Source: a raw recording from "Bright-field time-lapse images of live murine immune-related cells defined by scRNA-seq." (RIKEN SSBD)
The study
The depositors filmed single live mouse cells in bright field (Nikon Ti2-E, 20x objective), then isolated each with an automated cell picker and profiled it by single-cell RNA sequencing, which gave its type. One set covers three cell lines (T cell, leukemia, hematopoietic progenitor); the other, to which this file belongs, covers primary peripheral blood mononuclear cells (CD4+ T, CD8+ T and B cells).

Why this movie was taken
It is one of many recordings pairing a cell's appearance over time with its sequenced type, and was not chosen for any event. It shows one primary CD4+ T cell. There is no fluorescent marker: grey levels are optical contrast and depend on focus. One focal plane; 30 frames, 1 min apart, 0 to 29 min. The field is a 32 x 32 µm crop, enlarged 4x to 400 x 400 pixels (0.08 µm per pixel; original sampling 0.32 µm), with fixed contrast and no frames dropped or averaged. The crop appears re-centred on the cell in each frame (inferred), so travel cannot be read. No treatment or control is recorded; medium, temperature and substrate are unknown.

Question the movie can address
What do this cell's outline, size and internal texture look like from minute to minute, and do they change over 29 min?

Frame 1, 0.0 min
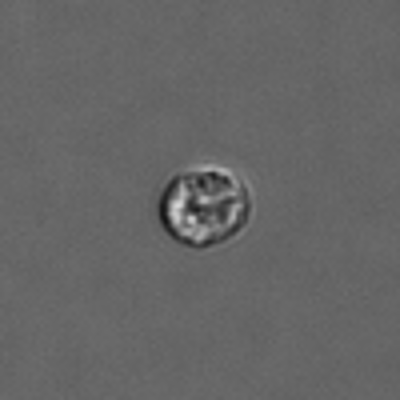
This CD4+ T cell is a primary mouse lymphocyte. Such cells normally circulate through blood and lymphoid tissue, scanning antigen-presenting cells with their T-cell receptors. In resting T cells a large, chromatin-dense nucleus leaves only a thin shell of cytoplasm for mitochondria and a few vesicles. An actomyosin cortex under the membrane sets the shape: even tension keeps the cell round, while chemokine or adhesion signals make it polarise, with an actin-rich front and a contracting rear uropod. The recording asks how steady outline, size and texture are in one undisturbed cell whose identity was later read from its RNA.

At the start the cell is compact and unpolarised, about 7 µm across, as expected for a small, unactivated lymphocyte rather than a growing blast. A continuous, sharp rim suggests an intact membrane, and no lamellipodium, uropod or bleb is evident, so the cortex is probably under fairly even tension. The slightly flattened, angular margin could reflect small cortical irregularities. The interior is coarsely mottled, with a darker, granular patch against one edge; clumped chromatin, nuclear folds or clustered organelles could all produce this, and unlabelled contrast at one focal plane cannot separate them. One frame cannot establish viability or activity.

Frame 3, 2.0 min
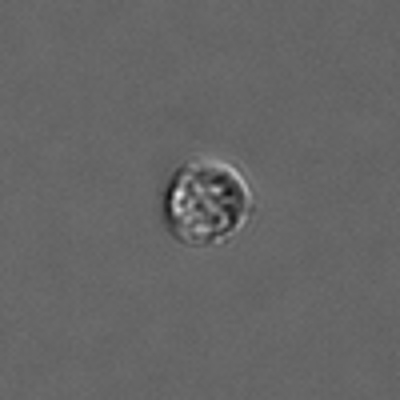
The T cell is not static: its interior is reorganised or re-presented from one minute to the next, while its overall size barely changes. The dark material seen first against one edge lies along the neighbouring flank by 1 min and still occupies that side at 2 min, among a new pattern of coarse spots. The cell also goes from slightly wide to nearly round, at about 7 µm throughout, so there is no sign of swelling, shrinkage or spreading.

A small lymphocyte held only loosely by its substrate could simply be turning or rolling, showing a new face of its nucleus and organelles. Myosin-driven cortical flexing or movement of the nucleus and organelles could do the same, and I cannot match enough features to decide. The rim now looks fainter and slightly bumpy along part of the margin, which may be mild ruffling or microvilli, though a focus shift would also weaken it. The cell has no clear front or uropod.

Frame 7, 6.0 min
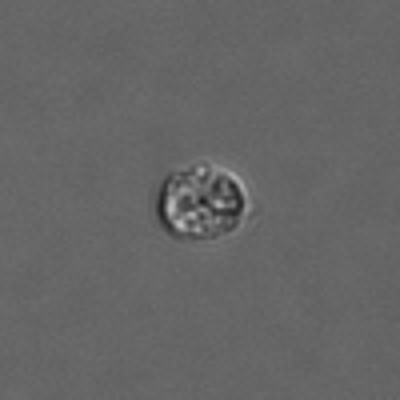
The T cell stays compact while its margin flexes slightly, without a lasting front or uropod. At 3 min it is an oval with one tapered end, at 4 min smoother and rounder, and at 6 min slightly oval again, about 7.4 by 6 µm. These changes are small: the cell is no longer at 3 min than at the start, and its length exceeds its width by only about 15 to 20% throughout. Uneven actomyosin tension could drive them, though a slightly non-spherical cell rolling over would also present different outlines.

At 6 min a rounded knob about 1 µm across sits at the margin beside a shallow dent, where only a slight bump showed at 5 min. It is probably a small bleb, ruffle or membrane fold; an attached vesicle is possible. One knob does not indicate apoptosis, and the cell has not clearly shrunk or fragmented.

The interior still re-patterns every minute, but the same half stays darker, so the dark flank noted earlier may partly be optical shading rather than a fixed organelle cluster.

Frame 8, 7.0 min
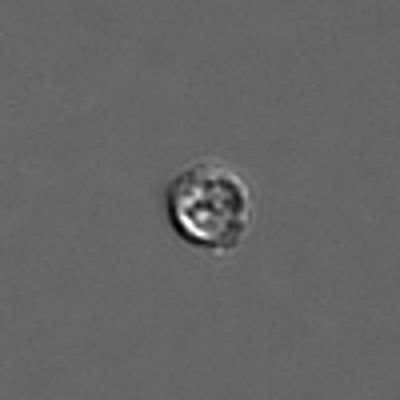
The T cell has lost the marginal knob and dent within a minute and is now more nearly round, at about 7 µm, apart from one local bulge. That speed suits a bleb or ruffle being retracted: blebs in other cells stop growing after 10 to 30 s, an actin cortex re-forms inside them, and they are pulled back over 1 to 2 min (PMC4632591). Rolling could equally carry the knob out of view, and would also present the wholly new interior pattern.

A pale, low-contrast cap now lies where the knob was, probably thin cytoplasm or out-of-focus membrane. On the far side, a granular lobe sits beyond a slight notch, with a spot under 1 µm wide at its edge. The spot may be a new protrusion, the old knob carried round, or attached debris. The rest of the margin is smooth, so the surface irregularity remains local, with no clear polarity and no evident volume loss.

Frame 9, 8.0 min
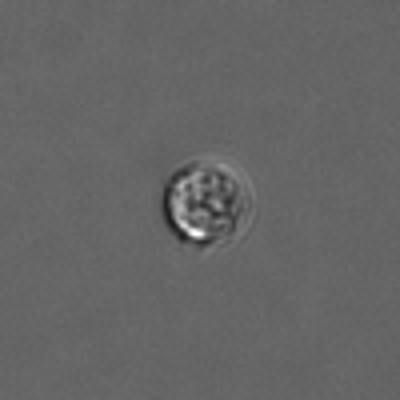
The T cell has returned to a nearly round, compact form: the granular lobe, notch and edge spot of 7 min are gone, and the dense body is about 6 to 6.5 by 7 µm. Such quick smoothing suits a cortex that pulls local bulges back in under fairly even tension, although turning could again have hidden them. Only a tiny dark point, well under 1 µm, remains at the margin.

On the flank away from it lies a faint crescent about 1 µm wide, following the cell from one pole around its side. A similar crescent with concentric lines bordered the same flank at 3 and 4 min, when the interior pattern was quite different. That favours diffraction from a cell slightly out of focus over a new lamella, though a thin, organelle-free sheet of cytoplasm cannot be excluded. The pale cap at 7 min may have been partly the same effect.

The interior is now more finely and evenly mottled, which could be another face of the nucleus and organelles or another focal level. The cell shows no clear polarity or fragmentation.

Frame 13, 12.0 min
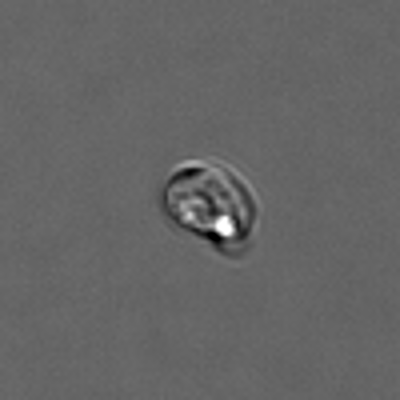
The T cell has broken its rounded symmetry, probably through a real cortical deformation. It stayed compact and near 7 µm across through 11 min, with only a slightly angular flank at 9 and 10 min. By 12 min it is drawn out obliquely to about 8 to 9 µm, with one flank flattened and a pale lobe projecting past a sharp notch at one end. Local actomyosin contraction could pinch the notch and push cytoplasm into the lobe as a bleb or early protrusion. Rolling alone explains this less well than the earlier changes.

The deformation follows a strongly refracting spot that shows at the margin at 10 min, over the middle of the cell at 11 min, and beside the notch at 12 min, brightest of all. It may be one vesicle or membrane fold carried about as the cell turns, or separate places where the curved surface acts as a lens; one frame per minute cannot link them. A smooth band borders the flank where the faint crescent lay, now with a sharper outer line, so thin cytoplasm is possible, though the crescent's fixed side still allows an optical contribution.

One frame cannot tell a front from a uropod, or starting motility from injury-related blebbing; no fragmentation is visible.

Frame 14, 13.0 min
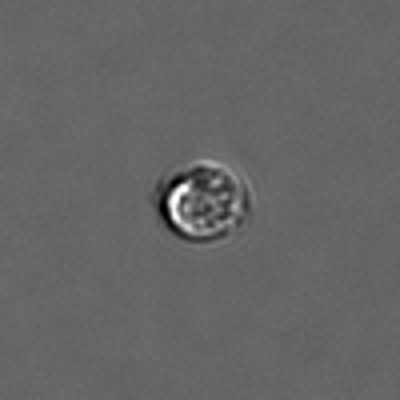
The T cell has undone most of the 12 min deformation within a minute: the lobe, notch and flattened flank are gone, and a compact, slightly oval body of about 6.5 to 7 µm remains. Such recovery suits a transient cortical contraction or bleb that relaxed or was pulled back by actomyosin, and argues against a stable front and uropod. It also makes progressive injury less likely, though it does not exclude it. If the cell turned as it rounded, a remaining lobe could be hidden above or below the focal plane.

Rounding is not complete: a small, faint corner still projects at one pole, with a shallow dent beside it, probably slack or folded membrane. The intense spot has vanished, which suits refraction at a fold or a vesicle now out of focus. The long bright arc inside one margin lies on a different flank, the one that has been bright-edged throughout, so it is not the spot spread out. The opposite band has shrunk to a faint crescent, with a small dark point beside it. If this was thin cytoplasm, most has been withdrawn, although defocus could contribute. The interior is again finely mottled.

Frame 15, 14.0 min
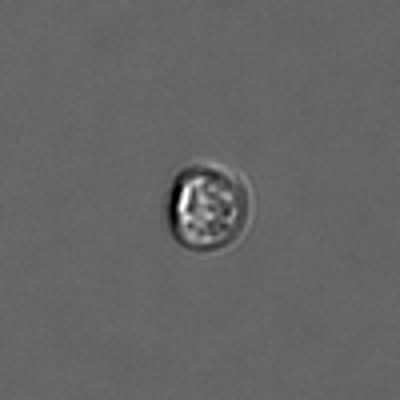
The T cell stays compact but redistributes its contents slightly: a smooth, organelle-poor margin about 1 µm wide again borders the flank where only a faint crescent remained at 13 min, while the opposite flank has straightened. The whole cell is about 6.5 by 7 µm, so this looks like reshaping rather than swelling. Its dark point and shallow dent are gone.

The band has its own outer rim, which steps outward from the dense body at one end. That favours a thin cytoplasmic fold or broad, shallow bleb beside an off-centre nucleus, perhaps filled as the cortex tightens on the flat side. However, bright and pale flanks have kept the same orientation while the interior re-patterns, so uneven illumination or defocus may exaggerate both. If the band is real, its return on one side hints at weak, fluctuating asymmetry, but no leading edge or uropod has formed.

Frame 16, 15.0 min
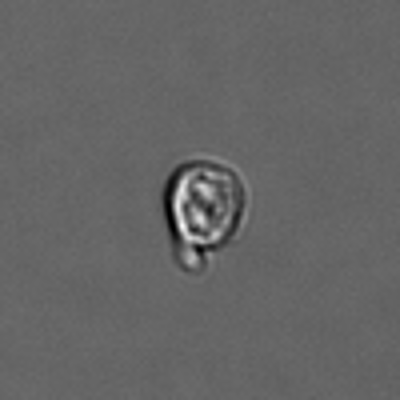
The T cell has pushed out a distinct rounded lobe at one pole within a minute, its clearest protrusion so far. The lobe is about 2 to 2.5 µm wide and extends roughly 2 µm beyond the body, bringing the whole cell to about 9 µm long. Its smooth outline and lack of granules suit a bleb: actomyosin tension raises internal pressure, and cytoplasm pushes the membrane out where the cortex is weak or detached. The lobe's outer wall runs on from the cell flank, with a sharp notch only on the other side, so it looks like part of the cell rather than attached debris.

The body is still about 6.5 by 7 µm but narrows toward the lobe, while the pale band along the far flank has thinned. Cytoplasm may have shifted from one to the other, although turning could also bring an existing lobe into profile. The lobe resembles the one at 12 min, which suggests recurrent deformation. It could also be a young uropod, but without a visible opposing front or a readable travel direction, polarity remains unproven.

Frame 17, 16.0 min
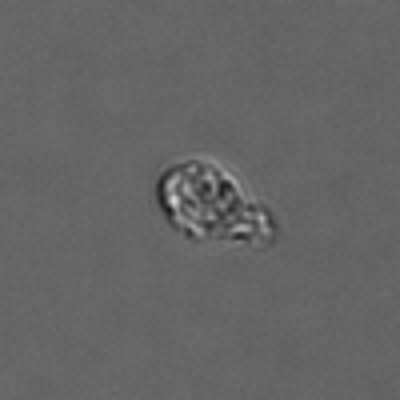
The T cell has taken on an elongated, hand-mirror shape, stronger evidence of polarity than anything before. A rounded body about 6 to 6.5 µm across now tapers through a broad neck into a rough extension some 3 µm wide, making the whole cell about 10 µm long. This extension contains coarse bright and dark structure, unlike the clear lobe at 15 min, so organelles or membrane folds probably occupy it and a simple fluid-filled bleb fits less well.

In polarised CD4+ T cells, mitochondria accumulate in the uropod (PMC9820519), and in migrating T cells the microtubule-organising centre lies there behind the nucleus (PMC2808253), so this could be one. A ruffling front is also possible, and without a travel direction I cannot choose. The extension lies roughly a quarter-turn from the earlier lobe, so either the cell swung round or it withdrew one protrusion and made another.

The rim is fainter and the interior finely mottled, which could mean a thinner, stretched cell or a focus shift. No separate fragments are visible.

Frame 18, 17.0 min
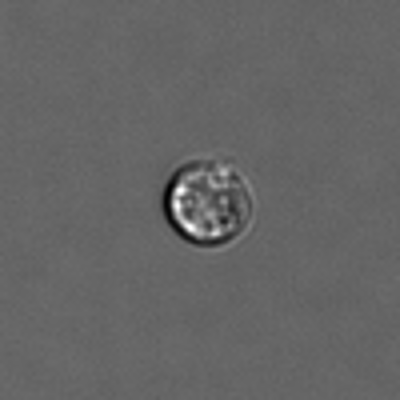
The T cell has abandoned the hand-mirror shape within a minute and rounded into a nearly regular disc about 7 µm across. The cortex has probably returned to even tension, drawing the extension's cytoplasm and organelles back into the body. The body is slightly wider than at 16 min and no detached piece is visible, which favours reabsorption over shedding. The dark rim with a bright inner arc is again on the flank that has carried it in almost every frame, whatever the cell's shape, so it is mostly optical shading and says little about local steepness.

At one margin the rim is interrupted beside a small cup-shaped feature, possibly a membrane fold left by retraction. It could also be the extension seen end-on if the cell tipped, so complete withdrawal is not proven.

The 16 min shape therefore now looks like a brief episode of polarisation or contraction, not a lasting front and uropod. Repeated recovery to a smooth outline makes progressive blebbing death less likely.

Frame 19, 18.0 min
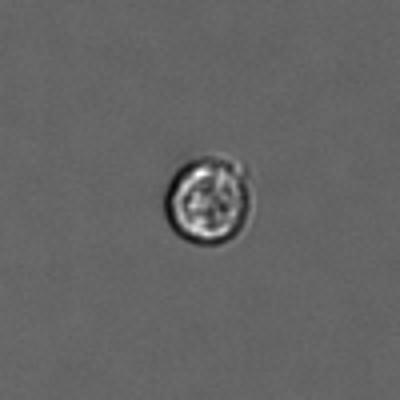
The T cell holds its rounded shape for a second minute, at about 6.5 to 7 µm, so its cortex probably remains under fairly even tension after the 16 min elongation. The dark rim now runs almost all the way round with a bright ring inside it. This suits an evenly rounded cell, though a focus shift could also thicken the rim. One flank is still clearly darker-edged than the other, on the same side as before, so directional optical shading persists on top of whatever the cell's thickness contributes.

One margin is still irregular: near the cup-shaped feature of 17 min, the rim is broken by a small bright nub under 1 µm wide, and a pale streak runs inward close by. This is probably leftover folded membrane or a small new bleb, and the streak could be a membrane fold or a nuclear indentation. The nub is too small to show renewed polarisation.

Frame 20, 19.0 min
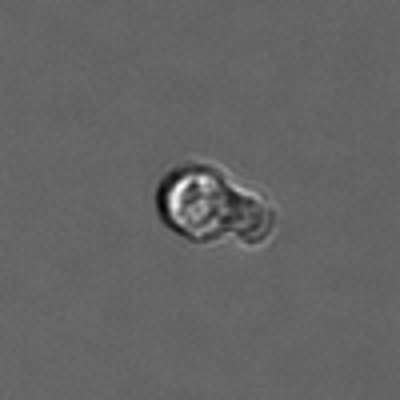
The T cell has polarised again: within a minute it has gone from a near-disc to a hand-mirror shape about 10 µm long, with a sharp notch on one side of a broad neck. The round body has narrowed from about 6.5 by 7 µm to 5.5 by 6.3 µm, while a lobe about 4 µm wide extends some 4 µm beyond it. This suits cytoplasm being squeezed out of the body, probably by cortical actomyosin contraction, and turning alone explains it poorly.

The lobe is dark and granular near the neck, so it probably holds organelles, as at 16 min. The nucleus probably stays in the round body. The curved, smoother margin around the tip could be a thin lamella or a bleb, though diffraction may add to it. A uropod and a leading protrusion both remain possible.

The lobe is not centred on the 18 min nub, so that nub need not have been its origin. A second episode shows that the 16 min shape was not a one-off, and the cell remains in one piece.

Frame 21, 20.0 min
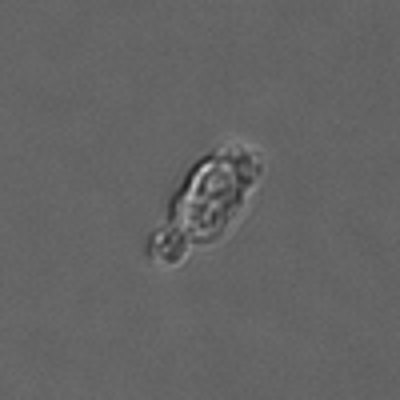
The T cell has stretched further instead of rounding up, and its two ends now differ, the strongest sign of front-rear polarity so far. It spans about 12.5 to 13 µm, against 10 µm at 19 min, while its main body has narrowed to about 5 µm. This suits contents being redistributed along an axis, probably by cortical contraction with actin-driven extension, and rolling cannot explain it. The cell covers only about a fifth more area than when round, no more than stretching at constant volume would give, so no spreading or swelling is needed.

At one end a granular knob about 3 µm wide hangs from a tight neck, as a uropod would. The opposite end carries an uneven, faint-edged lobe, a plausible ruffling front, though blebs at both poles remain possible. The 19 min lobe could have become either end, because the long axis has swung. The two textured zones in the body could be a squeezed, indented nucleus or a nucleus beside organelles.

The lower contrast suits a thinner, stretched cell, or a focus shift. The knob appears still attached, but pinching off or injury cannot be excluded.

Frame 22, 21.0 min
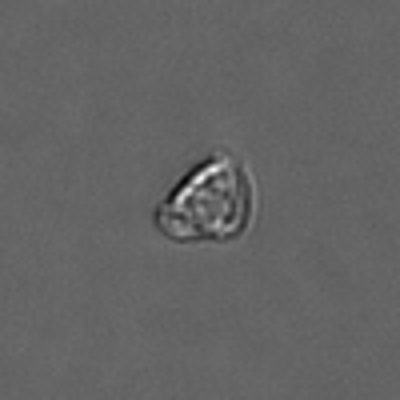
The T cell has pulled itself in rather than splitting: within a minute it shortens from about 12.5 to 13 µm to about 8 to 8.5 µm and becomes a blunt triangle about 7 µm across the other way. Cortical actomyosin contraction probably drew the cytoplasm from both ends back around the nucleus, though tipping of the cell could exaggerate the shortening.

The narrow-necked knob is gone. At roughly the same end, a lobe about 3 µm wide now joins the body across a broad base, with only shallow dents beside it. If this is the same structure, its neck has reopened and its contents are merging back. With no detached piece in the field, pinching off becomes less likely.

The faint-edged lobe at the opposite end has also gone, leaving a small irregular tip, so the polarity I favoured at 20 min did not last. The cell remains asymmetric: one flank is straight, perhaps held under tension, though its hard dark edge is on the side that optical shading always darkens. The curved flank carries a thin band that could be lamella or diffraction.

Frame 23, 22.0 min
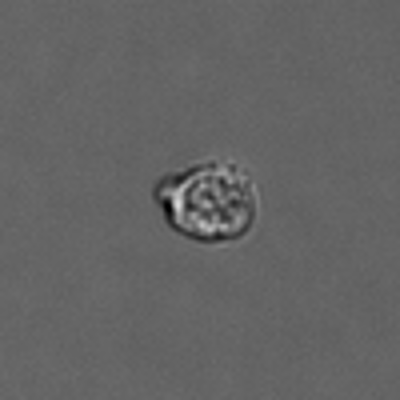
The T cell continues its recovery from the 20 min stretch. The blunt triangle has rounded within a minute into a body about 7.2 by 6.5 µm, and the straight, taut-looking flank has bowed outward. The cortex has probably evened out its tension, letting cytoplasm settle back around the nucleus, as after the 16 min episode.

Rounding is incomplete. At roughly the end that held the broad lobe, a small, faint knob about 2 µm wide now projects just over 1 µm. It may be the last of that lobe being drawn in, which would support merging rather than pinching off, but it sits further along the margin and could be a new bleb or a fold seen as the cell turned.

On roughly the opposite side the rim breaks into several bumps under 1 µm wide, probably ruffles or slack membrane left by retraction. Knob and rough margin hint at residual polarity, though neither is a convincing uropod or front. The coarsely mottled interior fills the body, and no separate fragment is visible.

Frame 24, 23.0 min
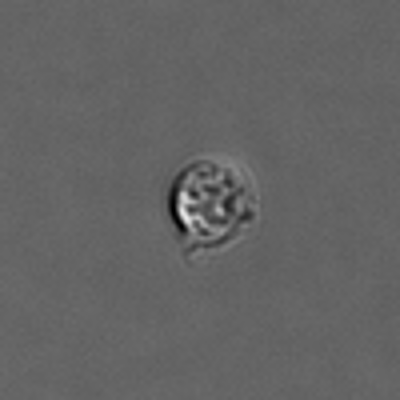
The T cell has nearly finished rounding up, with its dense body now about 6.5 by 7 µm. The knob seen at 22 min is gone and that flank is smooth, as expected if the cortex drew the membrane back in, though turning could have hidden it.

A faint, tapered tail a little over 1 µm long now projects from the margin, about a sixth to a quarter of the way round from the knob's position. It is not an isolated spike: a thin dark line continues from its base along the cell's edge, just outside the dense body, for about a quarter of the circumference and ends near a dark spot. That suits one thin membrane fold or narrow sheet with a free corner, perhaps slack surface left after the 20 min stretch. A retraction fibre still held by the substrate, or the knob's remnant carried round as the cell turned, remains possible. The tail looks too thin to hold organelles, so it is not a convincing uropod.

The small bumps opposite the old knob have given way to a pale band about 1 µm wide on the flank that often looks pale, so diffraction may account for much of it. There is no established polarity. The coarser interior may be another face of the nucleus or another focal level.

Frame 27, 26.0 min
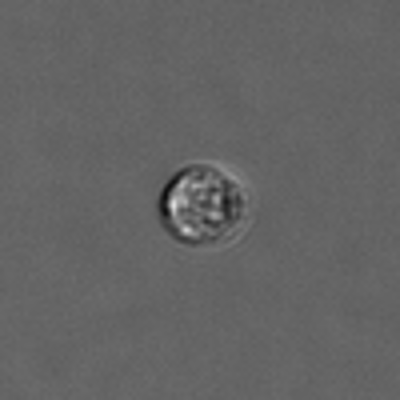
The T cell has settled back to a round resting shape, and its cortex now makes only small, brief protrusions instead of whole-cell stretches. The thin tail of 23 min is gone by 24 min, leaving a nearly smooth body. At 25 min a pointed nub about 1 µm long stands out on roughly the opposite side, while another stretch of margin is slightly flattened and rough. By 26 min both have smoothed, and the cell measures about 7 by 6.5 µm.

The nub is probably a small ruffle or bleb drawn back by cortical actomyosin, though turning could have hidden it. Because tail and nub each lasted so briefly and lay on different sides, the weak axis I suggested at 23 min now looks unlikely to be lasting polarity.

A pale crescent still borders one flank, either thin cytoplasm or diffraction. The interior keeps re-patterning, but the cell's size is preserved and no fragments appear, so progressive injury remains unlikely.

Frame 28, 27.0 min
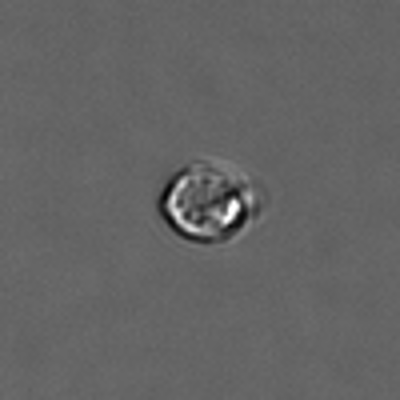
The T cell's cortex is deforming again, though far less than at 20 min. The dense body has gone from nearly round to about 7.4 by 6.3 µm, with a blunt corner at one end where two straighter flanks meet, as if tension there were uneven.

At the other end an intensely bright patch sits against a dark wedge, and a dark line runs from it into the cell. This is probably a membrane fold or the steep side of a bulge, like the bright spot at 12 min. Just outside lies a faint bump about 1 µm long, perhaps a small bleb or ruffle, and a pale band about 1 µm wide borders the neighbouring flank, possibly thin cytoplasm but on the side where diffraction has often shown one.

The interior is now smoother, with separate dark dots near its edge that could be organelles around the nucleus or chromatin clumps. No clear polarity has formed, so a single frame of this kind could be a passing flex as easily as the start of another stretch.

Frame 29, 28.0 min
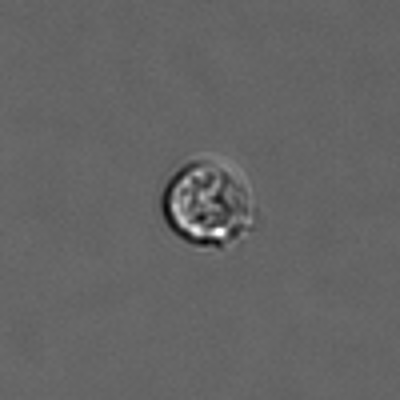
The T cell has rounded up again, so the deformation at 27 min was another brief flexing. The blunt corner has relaxed into a smooth curve and the cell is back to about 7 µm across, as expected if cortical tension evened out.

One stretch of margin is still disturbed: the rim ends in a small outward lip, with a bright spot just inside and a dark granule under 1 µm wide next to it. This is probably what remains of the 27 min fold and bump. Both lie about an eighth of a turn further round in the same direction, which suggests the cell turned, though a new fold could look the same.

The pale band did not move with them. It still borders the same flank, now smoother and more continuous, so a fixed optical contribution seems likelier, although thin cytoplasm remains possible. The interior is coarsely mottled again, and no lasting front or uropod has formed.

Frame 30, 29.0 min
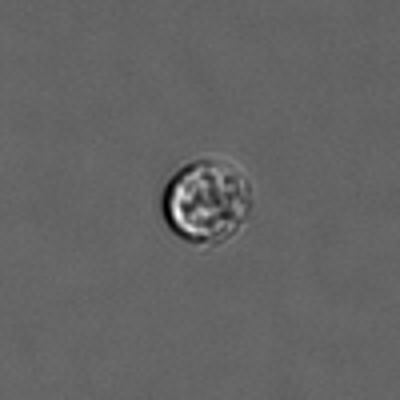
The T cell ends the recording rounded and compact, about 7 µm across, having smoothed its last disturbed stretch of margin. The lip, bright spot and dark granule of 28 min are gone, leaving only a short break in the dark rim. Cortical tension probably drew the fold in, though turning could have hidden it.

Coarse internal texture now reaches almost to the edge along part of the pale-banded flank, where the nucleus or organelles may have shifted or the cell may have turned. A faint crescent still borders the rest of that flank, and the opposite flank keeps its dark rim and bright arc. Both have kept these sides through repeated changes of shape and interior, so they are mostly optical and do not show a lasting cell axis.

Over 29 min, this cell repeatedly deformed, most strongly at 19 to 21 min, and returned to its starting projected size without visible fragmentation. That suits a live, flexible cortex with brief polarity, but neither sustained migration nor its trigger can be established here.

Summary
A circulating CD4+ T cell packs a large nucleus and little cytoplasm inside an actomyosin cortex. Even cortical tension keeps it round, while local contraction, weakening or actin growth lets it bulge or polarise. This cell began compact, about 7 µm across. Up to 11 min it changed outline only slightly, with a small marginal knob at 6 min that was gone by 7 min. At 12 min it stretched to 8–9 µm with a notch and lobe, then mostly rounded by 13 min. It elongated again at 15–16 min, was nearly circular at 17 and 18 min, and deformed most strongly at 19–20 min, reaching about 12.5–13 µm with a narrow-necked knob. It shortened by 21 min and was almost round by 23 min, despite a brief knob at 22 min and a thin fold with a tail at 23 min. Only small disturbances followed, and it ended about 7 µm across. Cortical contraction and relaxation probably drove these cycles. Recovery without visible fragmentation argues against progressive death, but no front–rear polarity lasted.

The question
The movie answers this partly. Outline clearly changes: compact and slightly oval at 0 min, nearly round at 17, 18 and 29 min, but notched or elongated at 12, 15–16 and 19–21 min, up to more than twice as long as wide. Projected area when rounded stays within about 10% of its median and is the same at the end as at the start, so there is no lasting growth or shrinkage, although true volume is not measured. Internal texture changes almost every minute, with no clear trend: once fixed shading is allowed for, consecutive minutes resemble each other hardly more than frames ten minutes apart, even if one is rotated to match. Simple spinning in the plane therefore does not explain it, but rolling out of the plane, moving organelles, nuclear deformation and focus shifts remain open. A dark, bright-edged flank and an often pale opposite flank keep the same orientation throughout and are mostly optical. One-minute sampling misses how protrusions start and re-centring hides travel. Two other CD4+ T cells in this dataset stayed nearly round while they were alone in view, so the strong stretching seen here is not universal, but three cells cannot show what is typical.

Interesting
1. Larger deformations came as separate episodes (12, 15–16 and 19–21 min) between rounded states. This could mean an excitable cortex repeatedly attempting polarity, or a response to weak adhesion or stress. I am confident of the episodes, but not of any rhythm or cause. Faster imaging of F-actin and myosin, with ROCK or Arp2/3 inhibitors and controlled substrate and temperature, would test this.

2. Extensions at 16, 19 and 20 min looked granular, unlike the clear lobe at 15 min. Organelles may have entered them, as mitochondria do in the uropod of polarised CD4+ T cells (PMC9820519), while simple blebs stayed clear. My confidence is moderate to low, since membrane folds could look similar. Nuclear, mitochondrial and uropod markers (such as phospho-ERM), with travel recorded, would decide.

3. Interior texture changed even while the outline stayed round, and it did so in the other CD4+ T cells too. The cell may be tumbling, or its nucleus and organelles may be moving inside. The change is clear, its cause is not. Fast z-stacks with surface beads and a nuclear dye would separate rotation, internal movement and focus drift.

